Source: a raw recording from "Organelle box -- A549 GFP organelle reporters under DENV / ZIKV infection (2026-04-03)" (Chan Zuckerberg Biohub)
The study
Live A549 human lung adenocarcinoma cells, each well carrying one GFP-tagged organelle marker, were imaged in 3D every 6 h on a spinning-disk confocal, in two uninfected wells, a Dengue-virus well and a Zika-virus well. The collection allows organelles and cell form to be compared across these conditions.

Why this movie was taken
It is one of nine LAMP1 fields from Zika well D1; companion movies show other fields of D1, Dengue well C1 and uninfected wells A1 and B1. It was not chosen for what it shows. Left panel: GFP-tagged LAMP1, a lysosome marker, as a maximum projection that may not span the cells' whole depth, reduced in size, gamma 0.7, brightest parts may saturate. Right panel: label-free phase of the same field, one plane. Scale 0.352 µm per pixel. Four frames, at 0, 6, 12 and 18 h after the first; filming began a few hours after virus was added, dose not given. No channel reports which cells are infected. Contrast is fixed across movies; bleaching, drift and focus are uncorrected. Cells can move, divide or detach unseen between frames, and fields of one well may overlap.

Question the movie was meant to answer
In a Zika-virus-exposed well, what do the LAMP1 signal and the cells' number, shape and arrangement do over 18 h, if anything, compared with uninfected wells?

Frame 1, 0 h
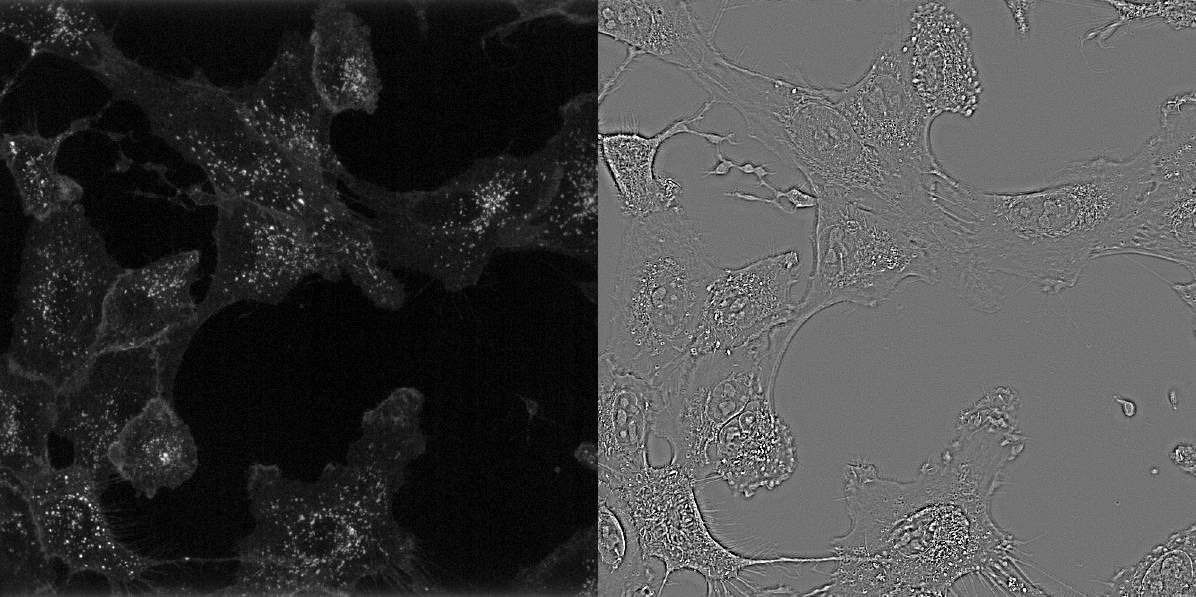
These A549 cells, an adherent lung epithelial cancer line, display their lysosomes through GFP-tagged LAMP1, a glycoprotein of the late endosomal and lysosomal membrane. Normally dynein draws these organelles along microtubules toward the centrosome and kinesins carry them outward, so their position reflects transport balance, nutrient state and stress (PMC9452499). In other work, Zika virus enters by endocytosis, fuses from acidified endosomes and replicates on remodelled ER, and infected cells of sensitive types may later vacuolate, round up and die. The experiment asks whether lysosomes and cell form change as exposure continues.

A few hours after virus addition, most cells are well spread in a sparse, partly connected network that leaves about half the substrate bare, with visible nuclei, broad lamellae and thin fibres anchoring their edges. Their LAMP1 sits mainly in many small, separate puncta. A cell at one end of the central bridge gathers many beside its nucleus, while its neighbours scatter theirs more widely. A fainter haze and outline probably mark LAMP1 at the plasma membrane. A few compact, granular cells and a beaded process already differ from the flat majority; migration, recent division or stress could explain them. Nothing identifies infected cells, so this variety serves as the baseline, not as evidence of infection.

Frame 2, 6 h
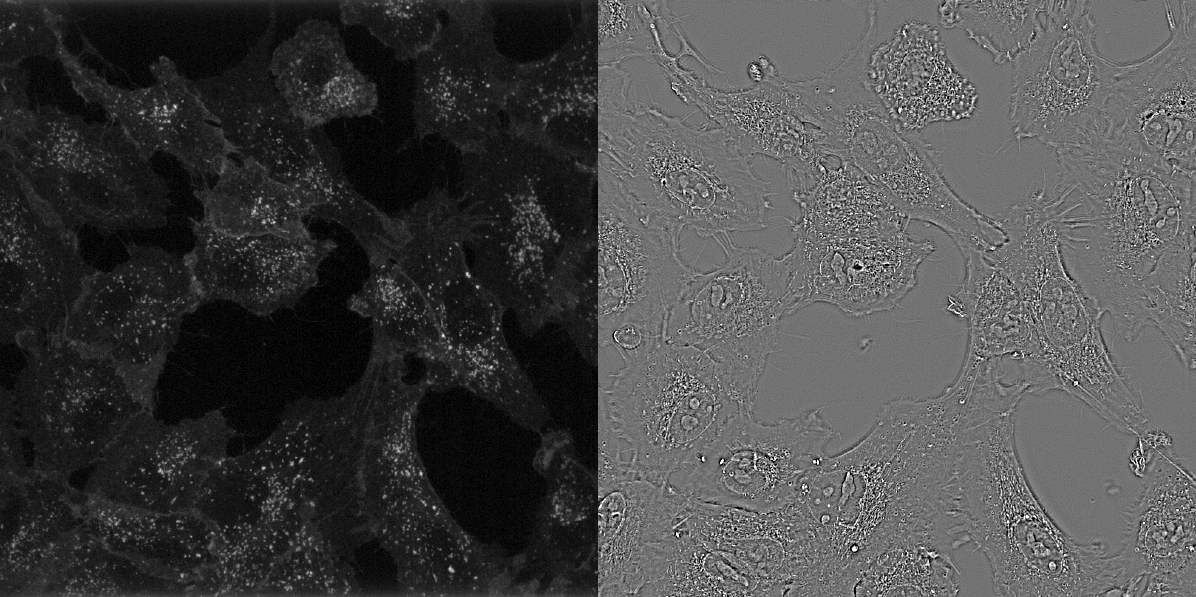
The cells have reorganised from a sparse network with one large open space into a more continuous, though still gapped, sheet, and bare substrate has fallen from about half of the field to about a quarter. About 24 cell bodies are now in view against about 18 before, several of them where there was bare substrate, and the bridge has given way to a new arrangement. Crawling and spreading probably drove this, with actin pushing lamellae forward while adhesions turned over. Division and entry from outside the field may also contribute, but 6 h steps hide both, so few cells can be matched with confidence.

LAMP1 still marks mostly small, separate puncta. Many cells gather them beside the nucleus and others disperse them, which suggests that lysosome transport still varies from cell to cell. The brightest puncta stand out about a quarter less than at 0 h while the haze holds level; this may reflect a different mix of cells, thinner cells or focus as well as less LAMP1 per lysosome. The granular upper cell, probably the same one as before, remains attached and ruffled around a dense LAMP1 cluster. Most cells stay flat with clear nuclei, and neither widespread vacuolation nor rounding is visible. That points to continued motility and probably growth, but it does not rule out infection.

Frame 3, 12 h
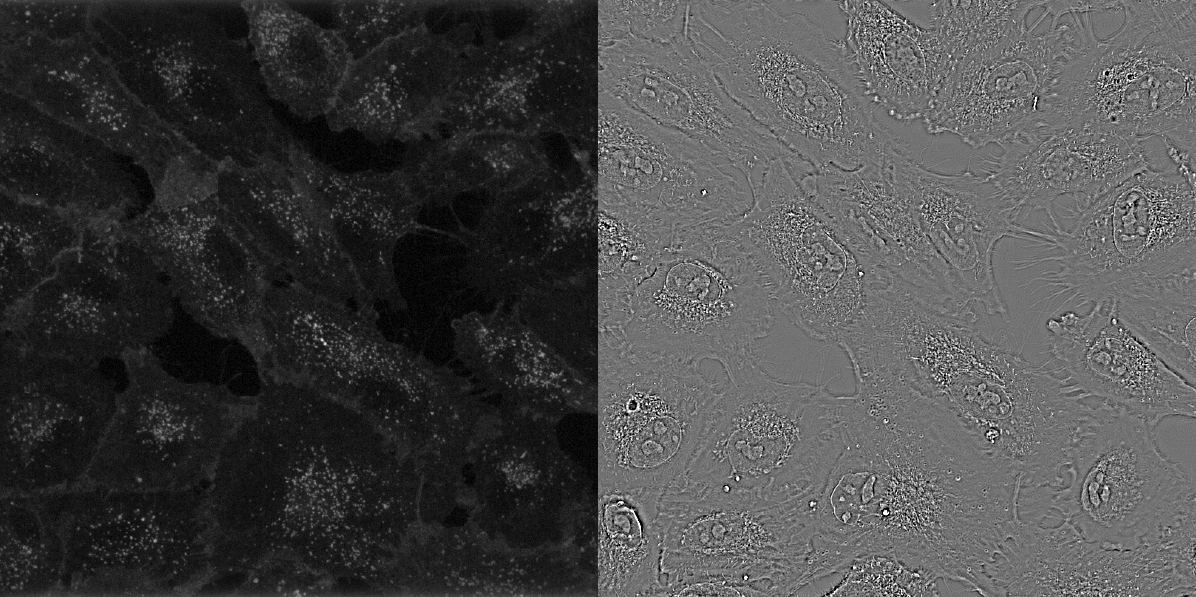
The cells have closed most of the remaining open substrate, from about a quarter of the field to about a tenth, so the gapped sheet is now nearly continuous. Broad, thin lamellae meet or overlap where the large central spaces were, and thin fibres still span one remaining gap, probably left by retracting edges or put out to anchor advancing ones. Cell bodies are about as many as at 6 h, so continued spreading and migration likely explain most of the closure; no division is caught. A granular cell near the top, perhaps the compact one seen earlier, now lies flatter against its neighbours with its nucleus visible; if it is the same cell, its compact shape was temporary.

LAMP1 remains in small, discrete puncta. Many cells collect them beside the nucleus: the very broad lower cell, probably already present at 6 h, holds a loose cloud to one side of a single large nucleus with several nucleoli, a smaller neighbour holds a tight cluster, and an elongated cell strings them along its axis. Transport balance therefore still differs between cells. The brightest puncta now stand out only a little more than half as much as at 0 h, while the surface haze is unchanged, so cell thinning or focus are likelier than an even loss of GFP. A few cells contain round, vacuole-like bodies near the nucleus, but these are isolated, and neither widespread vacuolation nor cell loss accompanies them. Infection remains unresolved.

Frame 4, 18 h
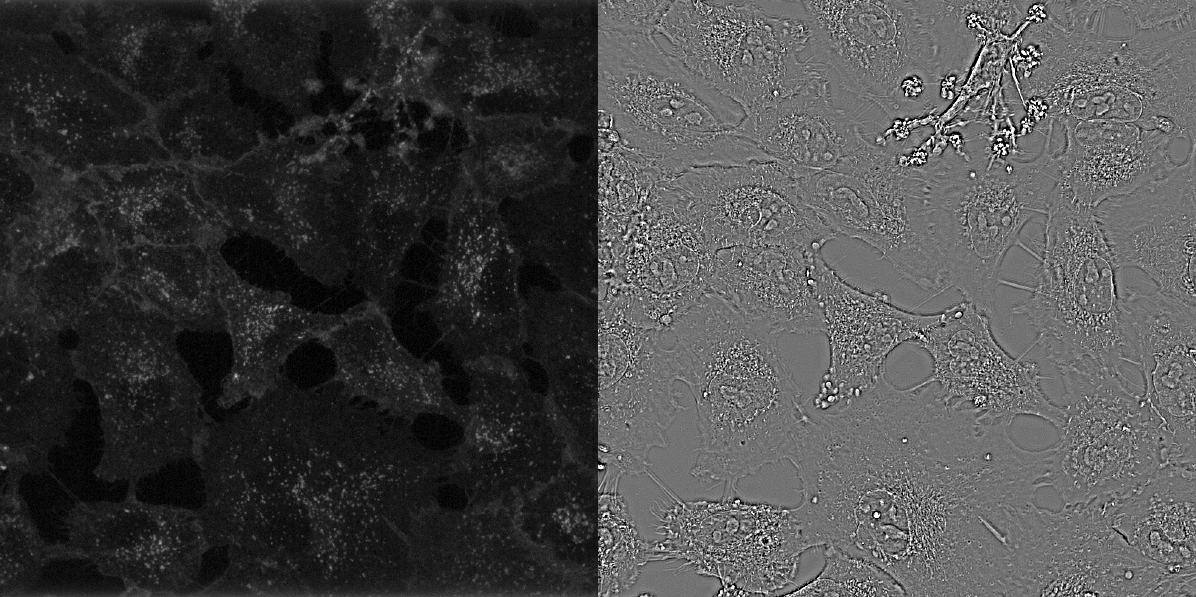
One cell near the top has probably died by apoptosis. It is now a set of thin, straight arms ending in clusters of small blebs, the whole spanning about 50 µm. This resembles the beaded protrusions through which dying monocytes fragment in other work, although those were not found in the epithelial lines tested there (PMC4490561), so retraction fibres carrying blebs are an alternative. LAMP1 puncta lie along the arms, and most bleb clusters carry roughly three times the haze of flat neighbours. Lysosomes may be passing into the fragments, but folded plasma membrane would also raise the haze. Either granular cell seen there at 12 h could be its source, though flat cells with clear nuclei also lie nearby and none can be matched securely.

The rest of the sheet stays attached, flat and nearly continuous; bare substrate is only slightly greater than at 12 h, at about a tenth of the field, now as several smaller gaps. Two central cells have concave edges and are joined by a narrow bridge, one with a beaded tail, suggesting retraction or perhaps a recent division. The very broad lower cell persists with its lysosomes more loosely spread. Puncta have dimmed a little further, to about half their contrast at 0 h, and look slightly more blurred while the haze is unchanged, so focus or cell thickness probably contributes. One death cannot be assigned to Zika, since blebbed remnants also occur in uninfected wells of this experiment.

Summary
A549 cells crawl and spread by extending actin-driven lamellae and renewing adhesions, while microtubule motors set where their lysosomes sit. LAMP1-GFP marks late endosomal and lysosomal membranes, with a fainter haze probably at the cell surface. At 0 h the cells formed a sparse, partly connected network covering about half the substrate. By 6 h they covered about three quarters, with cell bodies up from about 18 to 24, and by 12 h about nine tenths. Migration and spreading probably drove this; division, arrival from outside or drift may have contributed. LAMP1 stayed mostly punctate throughout, clustered beside the nucleus in some cells and dispersed in others. The brightest puncta lost about half their contrast, mostly by 12 h, while the haze did not change. Isolated cells held vacuole-like bodies, without field-wide vacuolation. At 18 h the sheet was still about nine tenths closed, two central cells had concave, retracted-looking edges, and one cell near the top had become blebbed arms, probably through apoptosis. Most cells remained flat and attached.

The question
The movie answers the question partly. Cells in this Zika-exposed field filled space from 0 to 12 h, stayed spread, and by 18 h included one probable death. LAMP1 remained in discrete puncta, with no uniform move toward or away from nuclei and no obvious field-wide swelling.

Three uninfected fields (two of well A1, one of B1) show nothing clearly different. One closed its bare substrate from about 31% to 5%; the other two changed little, so filling varies between fields. Puncta dimmed in all three, by about 10 to 35%, most where cover rose most. Dimming is therefore not specific to Zika, and cell thickness, crowding or focus may explain much of it. Blebbed bodies, vacuole-bearing cells and one-sided lysosome clouds also occur without virus. In other work, wild-type A549 cells kept their confluence for six days after low-dose Zika infection, while cells lacking the RNA sensor RIG-I died (PMC7349056), so an intact sheet does not exclude infection. With no infection marker and few fields, a small effect, or one confined to infected cells, would be missed.

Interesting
First, the fragmenting cell at 18 h carries LAMP1 along its arms and in its blebs. Lysosomal membrane, or LAMP1 on folded plasma membrane, may be parcelled into apoptotic fragments. Apoptosis is probable; its cause is unknown. Faster imaging with annexin V, a caspase-3 reporter, a lysosomal-lumen dye and viral envelope staining would test this.

Second, the very broad lower cell, probably in view from 6 h, keeps its lysosomes and granular cytoplasm largely to one side of a single large nucleus with several prominent nucleoli. The cloud probably surrounds the centrosome. In Zika-infected A549 cells, replication membranes also gather asymmetrically there (PMC13288479), so infection could produce such a cell, but uninfected cells show one-sided clouds too. Centrosome and double-stranded RNA or envelope staining would separate these.

Third, compact cells at 0 h and the two concave-edged cells at 18 h show up to about twice the diffuse LAMP1 haze of flat neighbours. Lysosome exocytosis might raise surface LAMP1, but thicker or folded membrane is at least as likely. Surface LAMP1 antibody staining, normalised to a membrane dye, would separate them.

